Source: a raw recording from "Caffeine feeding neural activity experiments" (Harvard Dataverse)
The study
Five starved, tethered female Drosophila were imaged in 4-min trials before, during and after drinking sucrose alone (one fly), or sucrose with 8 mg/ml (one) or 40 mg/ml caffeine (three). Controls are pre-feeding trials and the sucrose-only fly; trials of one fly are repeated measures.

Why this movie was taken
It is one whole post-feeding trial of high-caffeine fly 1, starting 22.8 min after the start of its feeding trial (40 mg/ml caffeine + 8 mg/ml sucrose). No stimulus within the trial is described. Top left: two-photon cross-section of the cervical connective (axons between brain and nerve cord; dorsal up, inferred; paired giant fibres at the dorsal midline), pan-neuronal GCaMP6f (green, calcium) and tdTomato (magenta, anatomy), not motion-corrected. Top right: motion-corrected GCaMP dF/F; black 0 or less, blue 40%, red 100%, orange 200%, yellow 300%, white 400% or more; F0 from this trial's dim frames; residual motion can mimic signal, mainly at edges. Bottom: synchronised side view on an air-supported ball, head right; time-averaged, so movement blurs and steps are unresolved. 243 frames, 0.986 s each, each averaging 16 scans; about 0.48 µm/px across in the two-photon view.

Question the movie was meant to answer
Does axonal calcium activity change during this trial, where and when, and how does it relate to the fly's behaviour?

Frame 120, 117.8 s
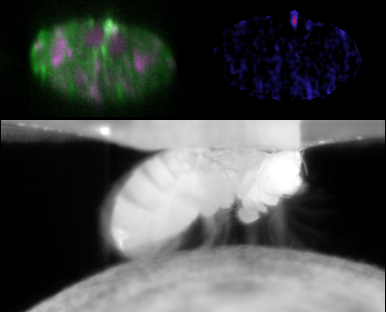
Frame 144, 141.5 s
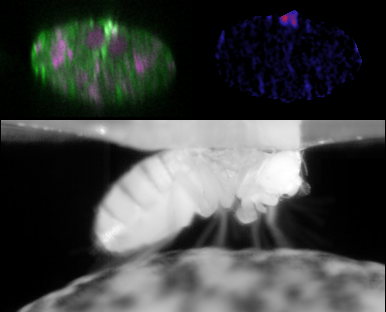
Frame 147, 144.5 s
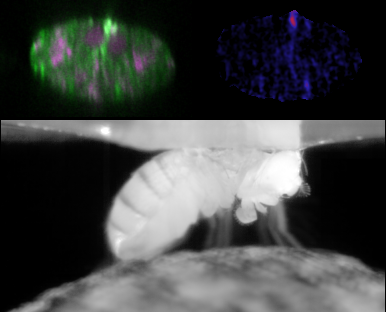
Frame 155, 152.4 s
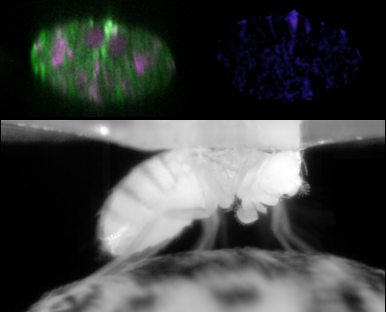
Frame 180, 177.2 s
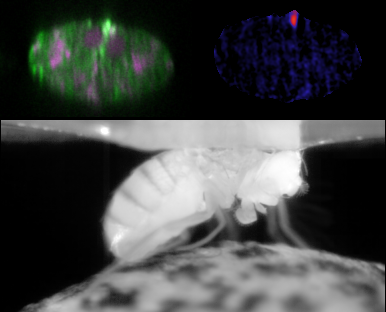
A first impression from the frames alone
Minutes-long calcium climb in dorsal-midline axons that follows no visible behaviour. Seen: dF/F here is near zero to weak in the first 45 s, comes in larger bouts from about 89 s, and is a compact spot near or above 100% in almost every view after about 180 s. It persists through walking slow-downs, foreleg rubbing, pauses, and curled or extended abdomens. The notes measured GCaMP relative to tdTomato about 30% higher here in the last 40 s than in the first 40 s, while tdTomato stayed level. Known: GCaMP6f decays within about a second, so a lasting plateau needs continued firing or a slow calcium source. Inference: prolonged firing, an internal state such as gut fullness, or drug-driven store release. The site is at an edge and the tissue drifted by about 2 µm, so part of the size may be optical.

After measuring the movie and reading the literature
Midline nerve fibres slowly brighten in one fly
In one recording of one fly that drank strong caffeine, calcium signal in a small bundle of nerve fibres between brain and nerve cord climbed over about three minutes, while its mouthpart became fixed in an extended position and its walking faded; whether these are linked, or due to caffeine, was not tested.

The tests that would settle this could not be run: no earlier or later trial of this fly was offered, and nothing here identifies the axons, records spikes or manipulates caffeine. What follows is one trial of one fly.

The neck connective carries axons linking a fly's brain and nerve cord. About 23 to 27 minutes after strong-caffeine feeding began, a compact group of dorsal-midline axons beside the giant fibres climbed in calcium signal. The motion-corrected dF/F averages 3% in the first 45 frames, 33% in frames 91-140 and 96% at the end. After I registered both channels on tdTomato, the GCaMP/tdTomato ratio doubled at the dorsal tip and rose about 1.4-fold in sub-midline tissue away from the edge. A bright axon about 3 micrometres away and the giant fibres rose about 12%.

Three measurements caution. The spot tracks slow drift (rho -0.82); tdTomato at the spot itself rose 11-13%; and second-scale ratio changes co-vary with spot tdTomato (r 0.5-0.7). A vertical image shift would change both channels equally, so drift cannot account for most of a 2.25-fold GCaMP rise, but the brief early bouts may be partly optical.

The claim that no visible behaviour accompanies the climb is too strong. The proboscis moves in and out for about the first 50 s, is held extended by about frame 90, as large bouts begin, and stays so. Ball motion falls from about frame 140. Over minutes the spot follows proboscis pose (rho 0.72); second by second it does not (-0.01). Two trends can coincide by chance, and the pose template was built from the last frames. Stillness alone is insufficient: seven early still frames are low.

None of the four other movies shows the same lasting climb. Two, both high-caffeine, show related dorsal events: a rise in fly 3 amid a broad tissue rise, and a reversible plateau of about 65 s in fly 2. Fly 2's plateau begins without a visible change of stance, which counts against a posture link: 1 of 2 high-caffeine flies with video. One sucrose-fed and one unfed fly show no plateau, too few to establish that caffeine matters.

The nearest paper, the source itself (PMC9411199), reports connective-wide waves after 29 minutes, starting dorsomedially with a rigid pose. What is left as new is an earlier, local, minutes-long ramp. I think it most likely accompanies the onset of a stiff, low-movement state (about 45%). Following this spot into the next deposited fly 1 trials is the deciding test.

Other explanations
(1) Internal state or direct drug-driven calcium, independent of behaviour (the first reader's view), about 20%. For: no second-scale behavioural correlate; fly 2's plateau starts without visible change. Against: minute-scale postural change in the main movie. Store release, firing and gut fullness cannot be separated here.
(2) Rest or tonic-posture neurons in ordinary behaviour, about 18%. For: rest-encoding descending axons lie medially near the giant fibres (PMC9605690). Against: early still frames are low (7 frames); fly 2 stands through low-signal time too.
(3) Proboscis-related axons, about 9%. For: timing of the proboscis lock. Against: active proboscis movement comes early, when the signal is low; ramping PE ascending neurons had a window just over 10 s; fly 2's extension train (about frames 85-103) comes without a plateau.
(4) Mainly optical (drift, focus, edge), about 8%. For: drift rho -0.82; tdTomato at the spot up 11-13%; ratio co-varies with spot tdTomato. Against: GCaMP x2.25 vs tdTomato x1.11, flat neighbour, interior rise, shift simulation. Out-of-plane motion was checked only through the tdTomato pattern, and sideways shifts only in GCaMP.

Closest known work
Nearest: PMC9411199 (opened, passages): same dataset, dorsomedial start and rigid pose; differs in time (>29 min), spread (whole connective) and time scale analysed (within 10 s of the wave peak). Left as new: a local ramp over minutes, before 29 min, in one trial. PMC9605690 (opened, passages): rest-encoding DNs medial near the giant fibres; no caffeine, no minutes-long ramp in the passages read. PMC10076225 (opened, passages): ascending neurons ramping in proboscis-extension trains, window just over 10 s. PMC6197219 (opened, passages): connective imaging of moonwalker neurons; no slow ramp in the passages read. PMC7920550 (not opened): gut-distension neurons; a lead only.

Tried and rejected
Drift or edge as the whole cause: judged unlikely, but a partial optical share is not excluded (see observation_details). Bleaching: total tdTomato 0.98-0.99. Whole-field gain: explains only 11-14%. Foreleg rubbing: raw r 0.05, detrended -0.06. Stillness alone: early still frames low, 7 frames. Fast proboscis coupling: detrended rho -0.01.
Processing: each frame averages 16 scans over about 1 s, binned and smoothed; that cannot create a three-minute trend but hides fast events and steps. F0 is taken from this trial's dim frames, so dF/F starts near zero by construction and its absolute size depends on that choice; the GCaMP/tdTomato ratio does not. I undid the stated GCaMP gamma and took the tdTomato display as linear (not verified). One optical section and one 4-min excerpt: start, end and out-of-plane extent are unknown.
Cross-movie limits: the a check ROI was the strongest dorsal riser in each movie, a selection bias. Smoothed log2 change was 0.75 (main), 0.61 (fly 3), 0.25 (sucrose), 0.25 (unfed), 0.22 (fly 2, whose plateau reverses). Against fly 3 as a replicate: the riser is on the left dorsal side (x88), other tissue reaches 0.46 at its 99th percentile, its tdTomato rose about 10%, and it has no video. Against fly 2: spot at the edge, image jumps during the plateau, tdTomato up to x1.08. Against clean controls: the sucrose fly's riser reached x1.33 in its last 20 frames.

